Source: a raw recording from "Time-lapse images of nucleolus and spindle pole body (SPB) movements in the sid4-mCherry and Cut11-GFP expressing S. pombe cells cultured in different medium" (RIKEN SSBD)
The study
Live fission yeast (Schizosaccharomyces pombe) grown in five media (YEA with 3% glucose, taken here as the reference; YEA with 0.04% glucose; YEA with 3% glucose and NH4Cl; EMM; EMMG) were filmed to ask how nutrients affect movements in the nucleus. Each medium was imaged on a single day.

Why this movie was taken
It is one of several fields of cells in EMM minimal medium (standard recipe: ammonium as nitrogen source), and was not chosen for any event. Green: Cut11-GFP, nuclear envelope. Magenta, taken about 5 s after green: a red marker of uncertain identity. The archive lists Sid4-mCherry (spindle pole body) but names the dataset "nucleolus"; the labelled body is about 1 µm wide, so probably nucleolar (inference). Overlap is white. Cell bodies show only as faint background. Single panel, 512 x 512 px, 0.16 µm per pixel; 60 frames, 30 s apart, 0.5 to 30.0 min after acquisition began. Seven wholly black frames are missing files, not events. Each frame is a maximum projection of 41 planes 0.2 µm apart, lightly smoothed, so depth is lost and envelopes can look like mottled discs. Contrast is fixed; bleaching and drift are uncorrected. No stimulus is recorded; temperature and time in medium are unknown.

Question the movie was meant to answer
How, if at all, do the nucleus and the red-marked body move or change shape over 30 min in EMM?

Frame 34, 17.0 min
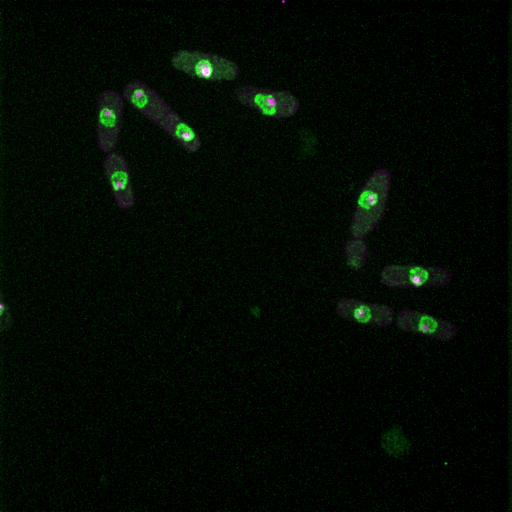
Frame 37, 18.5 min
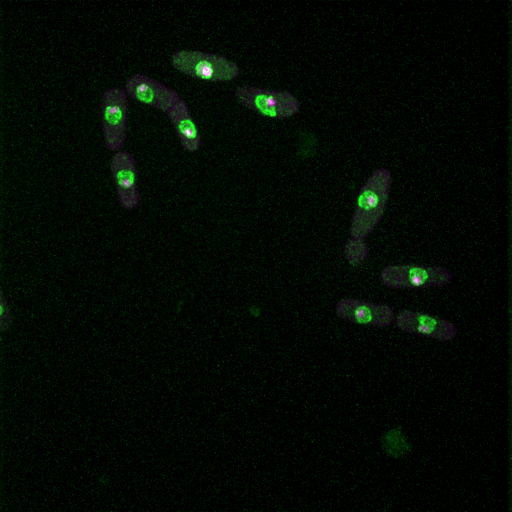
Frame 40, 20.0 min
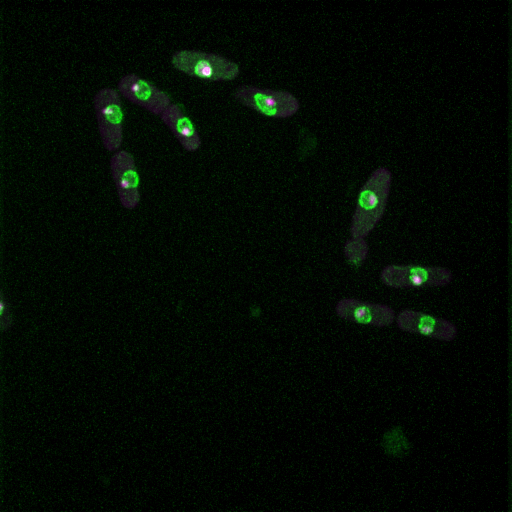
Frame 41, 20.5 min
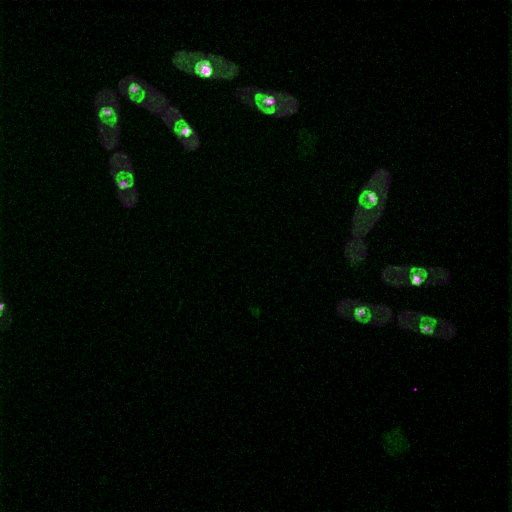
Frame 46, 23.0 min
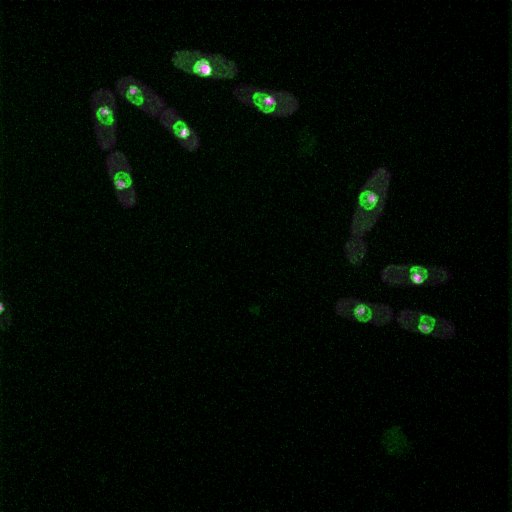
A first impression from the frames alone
Daughter separation occurs in two abrupt jolts, and the second falls between the two channels. Seen: the pair is straight at 18.0 min, bent about 40° at 18.5 min, holds at 19.0 min, then is bent only about 22° by 20.0 min. In the 20.0 min frame the red bodies are about 1 µm away from the Cut11 rings, and at 20.5 min the rings have caught up. Neither ring nor red body is doubled, so most of this motion fell in the roughly 5 s between channels. Inference: the wall failed on one side, then on the hinge side. The partial straightening suggests that two separate wall attachments were released, with a pause of 1-2 min.

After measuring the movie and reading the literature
Some yeast sister pairs bend, then partly straighten
In 2 of 5 fission yeast separations examined, the pair suddenly bent at the division wall and then partly straightened about 30 to 90 seconds later, which may mean the wall broke on one side first, though the wall itself was not visible.

When fission yeast divide, the wall around the septum must open before the daughters part. The tests that would show how it opens here (a wall stain, sub-second imaging, glucanase mutants, reduced turgor) cannot be run on these files. What follows is therefore motion that was seen, and a mechanism that was not tested.

In this EMM field the one separating pair is almost straight for 18 min (6.4 ± 0.6°), then bent 49° one frame later. Its outer edge opens a furrow of about 0.7 µm and its projected area rises about 5%. At 20.0 min the green stack still shows 45°; the red stack, about 5 s later, shows 26°, where the channels otherwise agree with an SD of 3.3°. The first reader's observation is right, with the bend corrected from 40° to 49°.

Several measurements go against reading the second jolt as a wall break. Two non-dividing neighbours carry the same green-red offset (0.83 and 0.68 µm; far cells 0.04-0.13) and slid about 0.9 µm with the upper daughter; the neighbours' own joint turned too. The inner-edge furrow at that moment is only about 0.1 µm above its baseline, less than a pixel, and area does not change. The pair later re-bends from 17° to 25° with both edges open, so rotation need not mean rupture.

Across movies, 2 of 5 separations bend and then straighten: this one and an isolated pair in 3YEA_field8 (5°, 21°, 7° in successive frames; faint but visible by eye). That pair has no touching neighbour in view, which weakens neighbour recoil as a general account but not slip on the substrate. Three do not: one jumps to 65° and stays bent, one bends slightly across missing frames, one opens nearly straight. No second EMM separation was found, so nothing can be said about medium.

Maximum projection removes depth, so tilt could change apparent angles and furrows; it could not easily make a 19° change in 5 s with steady area. Missing f39 and 30 s sampling blur the pause. Misregistration is excluded by the unshifted far cells.

A one-sided tear followed by hinge release is my favoured reading, at about 50%; group slip is close behind at 35%.

The record is silent on separation and no paper was found. The nearest opened paper, PMC4999543, describes hinged snapping in bacteria; PMC8471060 describes Agn1, turgor and Eng1 in S. pombe. Only the delayed partial straightening is left as new, after searches of open titles and abstracts alone; older microscopy of one-sided rupture may exist.

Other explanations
1. Slip or adhesive recoil of a four-cell group, wall unchanged at jolt 2 (about 0.35). For: in green f40-41, P1 -0.96, N1 -0.87, N2 -0.89 µm in x; the f49 rotation. Against: the pair's own joint changes 19°; the YEA pair has no touching neighbour in the crop, though it can still slip on the substrate. This is the first reader's own refuting condition and it is not excluded.
2. One continuous rupture undersampled at 30 s (about 0.1). Against: 48-49° in f37-38 and still 45° in green f40, though f39 is missing.
3. Misregistration, stage jump or splice (<0.02): far cells unshifted, f41 agrees with red f40.
4. Projection of out-of-plane tilt (about 0.05): could alter apparent angle and furrow; steady area argues against a large tilt, but depth is lost.

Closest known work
Nearest, opened in passages: PMC4999543, fast mechanical daughter separation in bacteria (about 10-20 ms) leaving hinged V-shaped sisters. Same: asymmetric fracture, hinge, V shape. Differs: bacteria; no delayed straightening in the passages read.
PMC8471060, opened in passages: S. pombe review; Agn1 erodes wall around the septum, then turgor and Eng1 finish the primary septum. Same: ordered enzymatic steps plus turgor. Differs: no daughter-motion kinetics.
PMC10890454, opened in passages: septins and glucanases; cites Ags1 and 'safe gradual cell abscission' (title only).
What is left as new: only the partial straightening 30-90 s after the bend, in 2 of 5 S. pombe separations.

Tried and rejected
First watershed mis-cut the pair before septum opening and underestimated the bend (used only for neighbour angles). A line fit included neighbouring pixels and gave impossible angles. Simple notch depth is confounded by bend and was replaced by depth below extrapolated edges, which is still bend-coupled: in the 3YEA_field8 pair that stays bent, the inner edge reads about -0.2 to -0.3 µm, but it read -0.1 to -0.24 before bending, so that reading cannot prove an intact hinge. Nuclear-jump screening returned mostly mitoses, arriving cells and tracking errors. Late fits of the faint YEA pair and late furrow values of the bent YEA pair (f56 on) are unreliable and unused.

